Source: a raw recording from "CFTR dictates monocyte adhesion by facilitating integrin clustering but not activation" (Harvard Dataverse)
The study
The authors ask how the chloride channel CFTR, mutated in cystic fibrosis, affects monocyte adhesion and integrins. This part of the archive holds flow-chamber recordings from three experiment days, with or without the chemokine CCL2 and with 0, 10 or 50 µM CFTR inhibitor.

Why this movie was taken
It is one of several short fields recorded per condition to compare monocyte behaviour under flow; it was not chosen for what it shows. Condition: 10 µM CFTR inhibitor (compound and timing not recorded), no CCL2 (inferred from the folder label), 14 September 2022. 'Adherence' is the assay name, not a description of each cell. The paper describes a chamber coated with P-selectin and ICAM-1. The source of the monocytes is not recorded for this assay. Single-panel greyscale transmitted light with DIC-like relief; nothing is fluorescent and integrins are not labelled. Dark bands at top or bottom appear to be channel walls. Flow is inferred to run right to left; shear stress and time since perfusion began are unknown. 30 raw frames, 0.1 s apart (inferred), 0 to 2.9 s; 512 x 512 pixels, about 0.97 µm per pixel (inferred). Fixed contrast, no registration or shading correction. No addition during the movie is recorded.

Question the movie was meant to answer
How do monocytes treated with this inhibitor dose, without CCL2, behave on the coated surface under flow?

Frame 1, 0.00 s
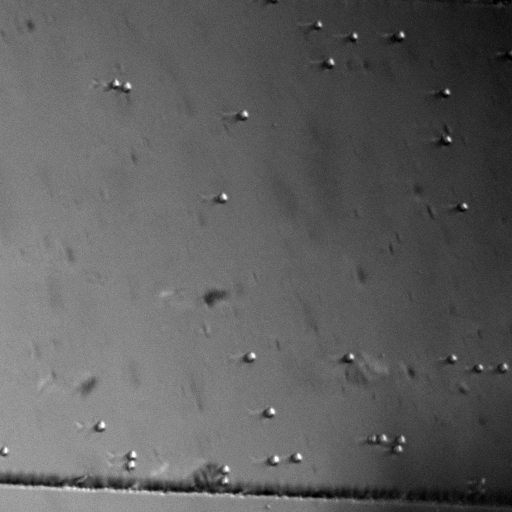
Monocytes are being drawn through a flow chamber whose floor stands in for inflamed endothelium, coated, according to the paper, with P-selectin and ICAM-1. In work on other leukocytes, PSGL-1 on the cell's microvilli forms bonds with P-selectin that load and break within fractions of a second, so flow makes the cell tether and roll. Firm arrest needs the integrins LFA-1 and Mac-1 to shift into high-affinity shapes that hold ICAM-1, a switch that chemokines such as CCL2 can trigger. Here CCL2 is absent and the cells have had 10 µM CFTR inhibitor, so the test is whether they pass, roll or hold without that added signal. Integrin state has to be inferred from motion.

Roughly thirty monocytes lie at or near the floor, most of them sharply focused, compact and round, about 10 µm across. None is visibly flattened or polarised, so spreading and crawling have not evidently begun. Most are single, but several sit in pairs or a small group, perhaps because captured cells help catch others or because they arrived clumped. The faint streaks beside the cells point downstream under the inferred flow. Membrane tethers would trail upstream; slings, tethers that have broken and swung ahead of a rolling neutrophil, do lie in front (PMC4928115), but these streaks look much alike from one single cell to the next, so they are more likely optical. One frame cannot separate rolling from arrest.

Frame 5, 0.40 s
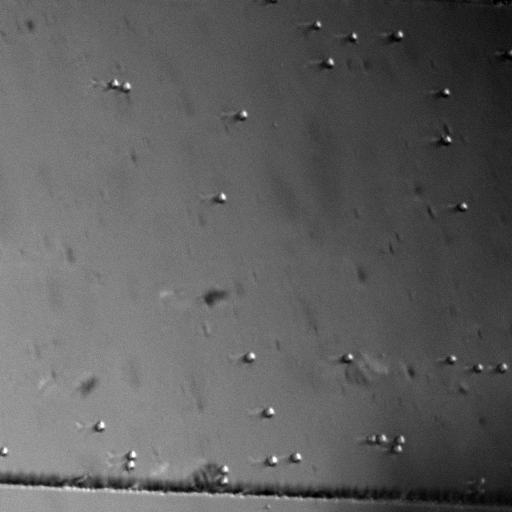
The monocytes are held by the coated floor but are not fully arrested: many creep downstream by about half to one micrometre in 0.4 s, roughly 1-3 µm/s, while the channel wall and the marks near it stay put, so stage drift is unlikely. The fastest two, one near the upper wall and one near the lower wall, cover nearly 2 µm, but several barely move and cannot be told from stationary ones over so short a time.

This slow, same-direction creep fits rolling, in which P-selectin bonds break at the rear as new ones form at the front. Rotation is not resolved, so sliding remains possible. Intermediate-affinity integrin binding to ICAM-1 could also be slowing the cells, but motion alone cannot separate it from selectin braking. Touching cells and the small group keep nearly the same spacing, as expected if each feels similar drag and bonding. The fast cell near the lower wall, though, already pulls away from a neighbour just upstream that moves only about half a micrometre, so grip differs from cell to cell. No tracked cell detaches, and all remain round.

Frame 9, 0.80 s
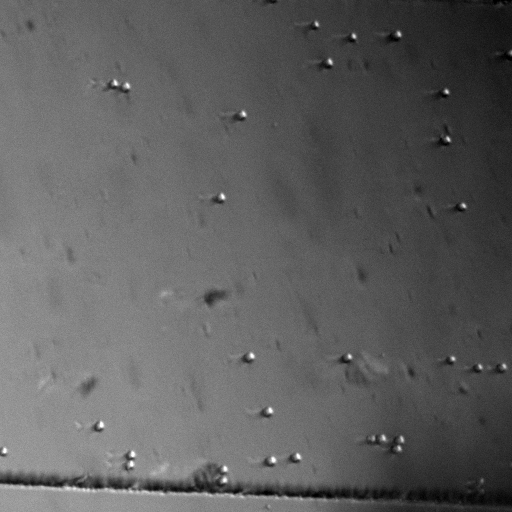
The monocytes keep creeping downstream while staying bound, so over 0.8 s their adhesion looks like continual bond turnover under load. Many single cells advance by another half to one micrometre and a few by about 1.3-1.9 µm, while the wall and surface marks stay fixed. The smallest shifts are a few tenths of a micrometre, so individual slow cells remain uncertain.

Neighbours still differ clearly. Of the two monocytes side by side near the lower wall, the downstream one moves about 1.3 µm and the other about 0.3 µm, widening their gap to over 2 µm more than at the start. Since both should feel similar drag, the difference probably lies in bond number or strength, through PSGL-1 display, local coating density or integrin engagement. The nearby small cluster also barely shifts, by 0.3-0.5 µm, perhaps because its cells hold or shelter one another.

No cell visibly releases or spreads. Without CCL2 and with the inhibitor, capture is thus well maintained here, but an untreated comparison is needed to assign any of it to CFTR.

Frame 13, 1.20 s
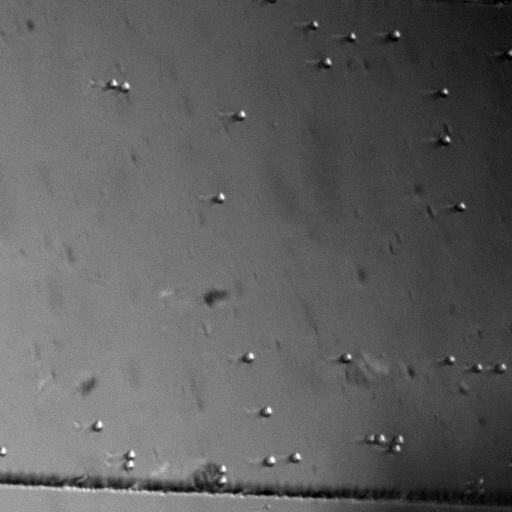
The monocytes keep creeping downstream while bound, and their pace now varies over time as well as between cells. The small cluster near the lower wall, which barely shifted before, advances by about 1 µm with its spacing nearly intact, so all four of its cells have roughly doubled their pace together. The faster cell of the nearby side-by-side pair slows to about 0.9 µm, while its neighbour moves only 0.2 µm. Wall and surface marks stay in place.

The cluster quickens gradually over several tenths of a second, with no halt and jump that can be resolved, which fits many small bonds sharing the load and failing a little faster than before. Because its cells change pace at the same time, they are probably coupled by contact or by the flow around them, and any sheltering within the cluster does not hold it still. The slow cell of the pair stays slow, so its stronger grip seems to last, whether it comes from ligand, integrin state or coating.

All cells followed stay attached and round. Over 1.2 s this looks like sustained slow rolling or sliding, with no clear group-wide shift to firm arrest.

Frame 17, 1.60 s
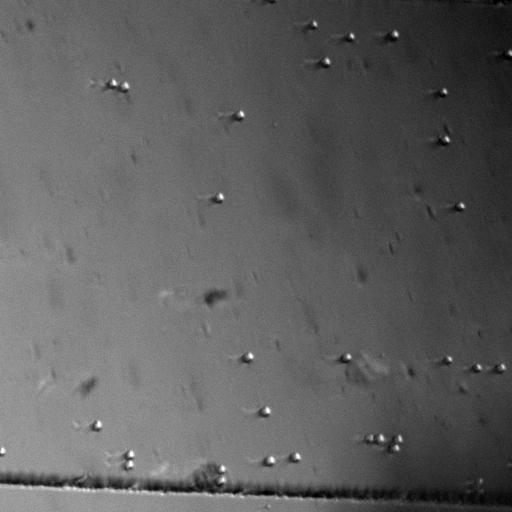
The monocytes remain bound and keep slipping downstream, so bond loss and replacement still roughly balance under load. Most advance by about 0.5-1.5 µm, while the wall and surface marks stay put. The leading cell of three in a loose row covers about 2.3 µm (nearly 6 µm/s) and widens the gap to the cell behind it.

About half of its advance comes as one hop of 1.2 µm in the first tenth of a second (about 12 µm/s), after which it settles to 3-5 µm/s, faster than before the hop. That fits the failure of one bond or tether carrying much of the load: in rolling neutrophils on P-selectin, each tether break gives such a microjump (PMC4928115). The remaining bonds then hold the cell less tightly, but it still looks braked, since unbound cells in the stream would usually travel much farther. No tether is seen here, so the trigger is inferred. A monocyte beside a patch on the floor moves only about 0.4 µm, too little to separate slow rolling from a brief hold.

The cluster again shifts together, by about a micrometre. No cell spreads or leaves, and nothing suggests a general switch to integrin-mediated arrest.

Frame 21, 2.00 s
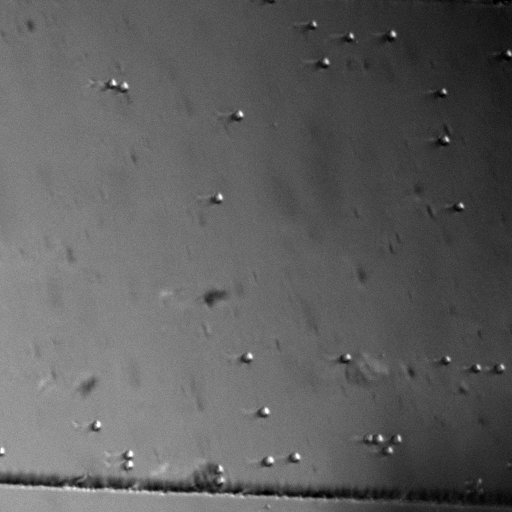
One monocyte of the small cluster near the lower wall loses its hold in two stages: for about 0.2 s it quickens to roughly 8 µm/s, leaving the pace of its neighbours, and then slips 4.6 µm in the last 0.2 s (about 23 µm/s), some 6 µm in all. Its three companions advance only about a micrometre, so local bonds failed, either between this cell and the coated floor or between it and its neighbour. It also swings about 2 µm toward the wall, perhaps pivoting around the adjacent cell or deflected by flow around it.

The gathering speed fits bonds failing in sequence: as each one breaks, the rest carry more load and give way sooner. The cell remains near the floor, and even its fastest step is slow for a cell free in the stream, so it may still be tethered; complete detachment is not shown. The cluster's shared pace therefore did not mean lasting attachment among its cells.

The row's leader slows to about 1.5 µm in this interval, in small steps, and most others keep creeping, round and held.

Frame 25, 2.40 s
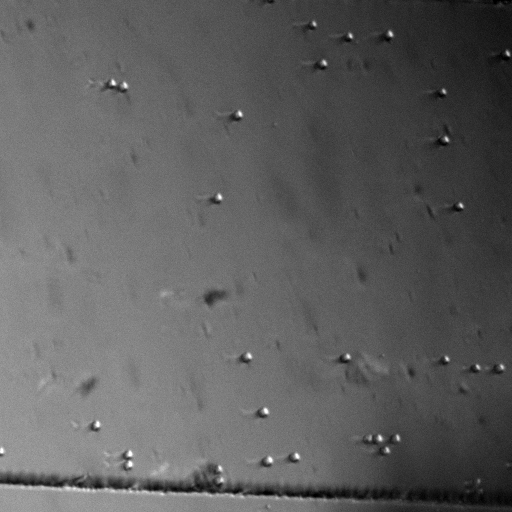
The monocyte that broke loose in the small cluster is being braked again. After its slip at about 23 µm/s, it covers nearly 3 µm in this interval (about 7 µm/s on average), spread over several small steps, and stays in focus beside its companions. The two leading companions creep about half a micrometre, while the cell it was touching quickens to about 1.3 µm, perhaps because it has lost a neighbour that shared its load or sheltered it. This supports a partial release: new bonds to the floor, probably P-selectin with PSGL-1, took up the load before flow could carry it off. Contact with another cell or an ICAM-1-bound integrin could also be helping.

Two monocytes near the upper wall also slip faster than those around them, by about 2-3 µm. One of them has led most of the field from the start and simply quickens further, as a cell with persistently weak grip would. The other speeds up afresh and drifts over a micrometre across the flow as well, perhaps because its bonds lie off-centre and swing it sideways as they fail. The loose row's leader continues slowly at about a micrometre.

Most others shift by half a micrometre or so, still round and held. Brief slips followed by recapture fit transient adhesion; no cell spreads, so integrin-mediated arrest remains unproven.

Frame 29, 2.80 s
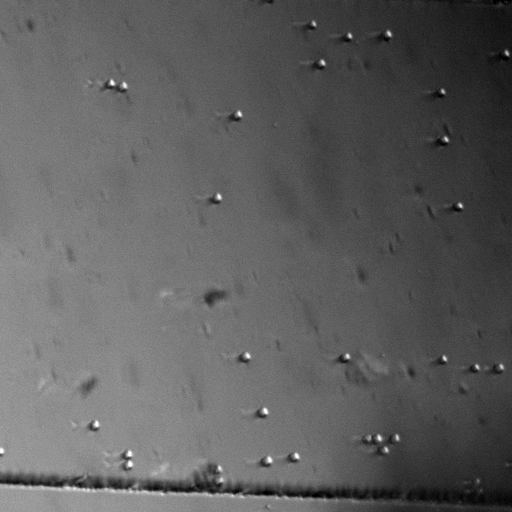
The cell that broke loose from the small cluster keeps slowing, to about 1.3 µm in this interval (roughly 3 µm/s), but still moves nearly twice as fast as its companions, which creep 0.6-0.8 µm. Replacement bonds have therefore taken up most of its load within about half a second of the slip, without yet restoring the common pace. Motion does not identify them: P-selectin with PSGL-1 is likely, but ICAM-1-bound integrin or contact with a neighbour could contribute.

The loose row's leader now speeds up again, covering about 2.2 µm (5-6 µm/s) and drawing well ahead of its followers. This time it moves in several steps of similar size with no single hop, as if its few bonds are turning over quickly. The quicker monocytes near the upper wall have slowed, to about 1.5 µm. Most others move around half a micrometre, close to the measurement limit, so some could be briefly stationary.

Over 2.8 s, the followed cells stay round and near the floor, releasing locally without visibly escaping. Slow rolling or sliding with rebinding remains the best reading. Lasting arrest would need longer observation, and any effect of CFTR inhibition needs untreated cells for comparison.

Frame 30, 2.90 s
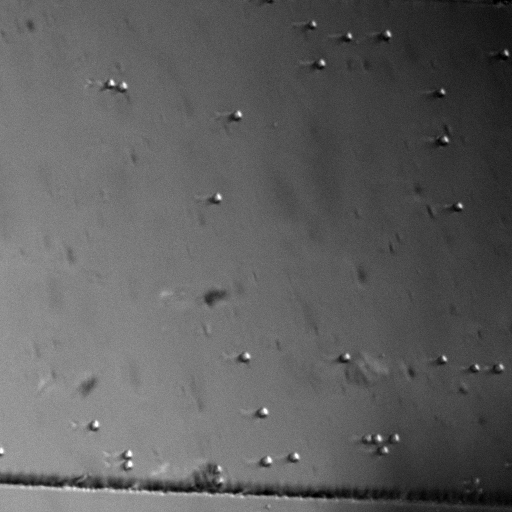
The monocytes stay held on the coated floor, with no large step, release or spreading in this last 0.1 s. Each cell moves too little to see by eye, but together they still advance downstream by about 0.16 µm on average while the floor marks stay put, so the field is creeping at its usual 1-2 µm/s and has not arrested. Another large slip among the cells followed can be ruled out, since a jump like the earlier one at over 20 µm/s would have covered 2 µm. The cell that broke loose from the small cluster remains near its companions, still a little faster than they are, so its recapture holds to the end of the recording.

Over the whole movie, the monocytes remain captured without CCL2 and with CFTR inhibitor present, mostly creeping slowly, with occasional local slips and rebraking. P-selectin bonds turning over probably carry much of the load, but an integrin contribution cannot be excluded: in neutrophils, P-selectin binding alone can extend nearby β2 integrins in under a second (PMC9692129). This field alone cannot show whether the inhibitor changed either.

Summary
Roughly thirty monocytes were already bound when recording began and stayed captured under flow. P-selectin bonds to PSGL-1 probably hold them: bonds at the rear break under load while new ones form ahead, so the cell is slowed without being fixed. Between 0 and 2.9 s all the cells followed moved downstream, typically by 4-6.5 µm (median about 5 µm, nearly 2 µm/s) and over a range of about 1-5 µm/s, while the wall and floor marks stayed put. Half-micrometre steps that were ambiguous alone add up to clear movement.

Pace varied locally. The leader of the loose row hopped 1.2 µm just after 1.2 s and surged again between 2.4 and 2.8 s. One cell in the small cluster sped up from 1.6 s and slipped about 6 µm by 2.0 s; by 2.8 s it had slowed to roughly twice its companions' pace. One cell near the upper wall was quick throughout, and both it and a neighbour sped up around 2.4 s, then slowed. No followed cell spread, polarised or visibly escaped.

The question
With 10 µM inhibitor and no CCL2, these monocytes stay captured and creep slowly, with occasional slips and recapture; none followed arrests for the whole recording. Comparing 0.00 s with 2.90 s shows this best: even the slowest advance about 2.5 µm. The 1.60 and 2.00 s frames bracket the slip, and 2.90 s shows the cell still held.

The movie answers the descriptive question partly. Brief arrests are hard to resolve, rotation is not seen, and later arrest could be missed; no uncaptured cell was seen crossing, though very fast or unfocused ones could be missed. It cannot show whether the inhibitor acted on CFTR or integrins. Two untreated fields without CCL2 from the same day creep at similar rates (medians about 1.9 and 2.2 µm/s, with few or no cells holding still), whereas in an untreated CCL2 field more than half the cells stay put. So the creep here resembles the no-CCL2 baseline, and an inhibitor effect would more likely show with CCL2 present. These are single fields with very different cell densities, so replicates are needed.

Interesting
First, the cluster cell speeds up in stages, slips, shifts across the flow and is largely recaptured within about half a second. A few off-centre bonds failing in turn, or contact with its neighbour, may have swung it. The slip is clear, its cause uncertain. Faster imaging with P-selectin or PSGL-1 blockade, compared with ICAM-1 or β2-integrin blockade, would test which bonds catch it.

Second, two neighbours near the lower wall diverge, one advancing about 7 µm and the other about 2.7 µm. They probably differ in PSGL-1, integrin engagement or local coating. The difference is well measured, but from one pair. Labelling the coating and surface receptors, then tracking many cells over the same spots, would separate these.

Third, close pairs behave differently. The two leading cells of the cluster keep their spacing to about 0.3 µm while travelling 5 µm, but three other close pairs shift relative to each other by 1-1.7 µm. Some cells may therefore stick together while others only happen to lie close. Confidence is low: at these distances a rolling cell turns only about a sixth of a revolution. Surface beads would reveal rotation, and sparser seeding would test cell-cell adhesion.

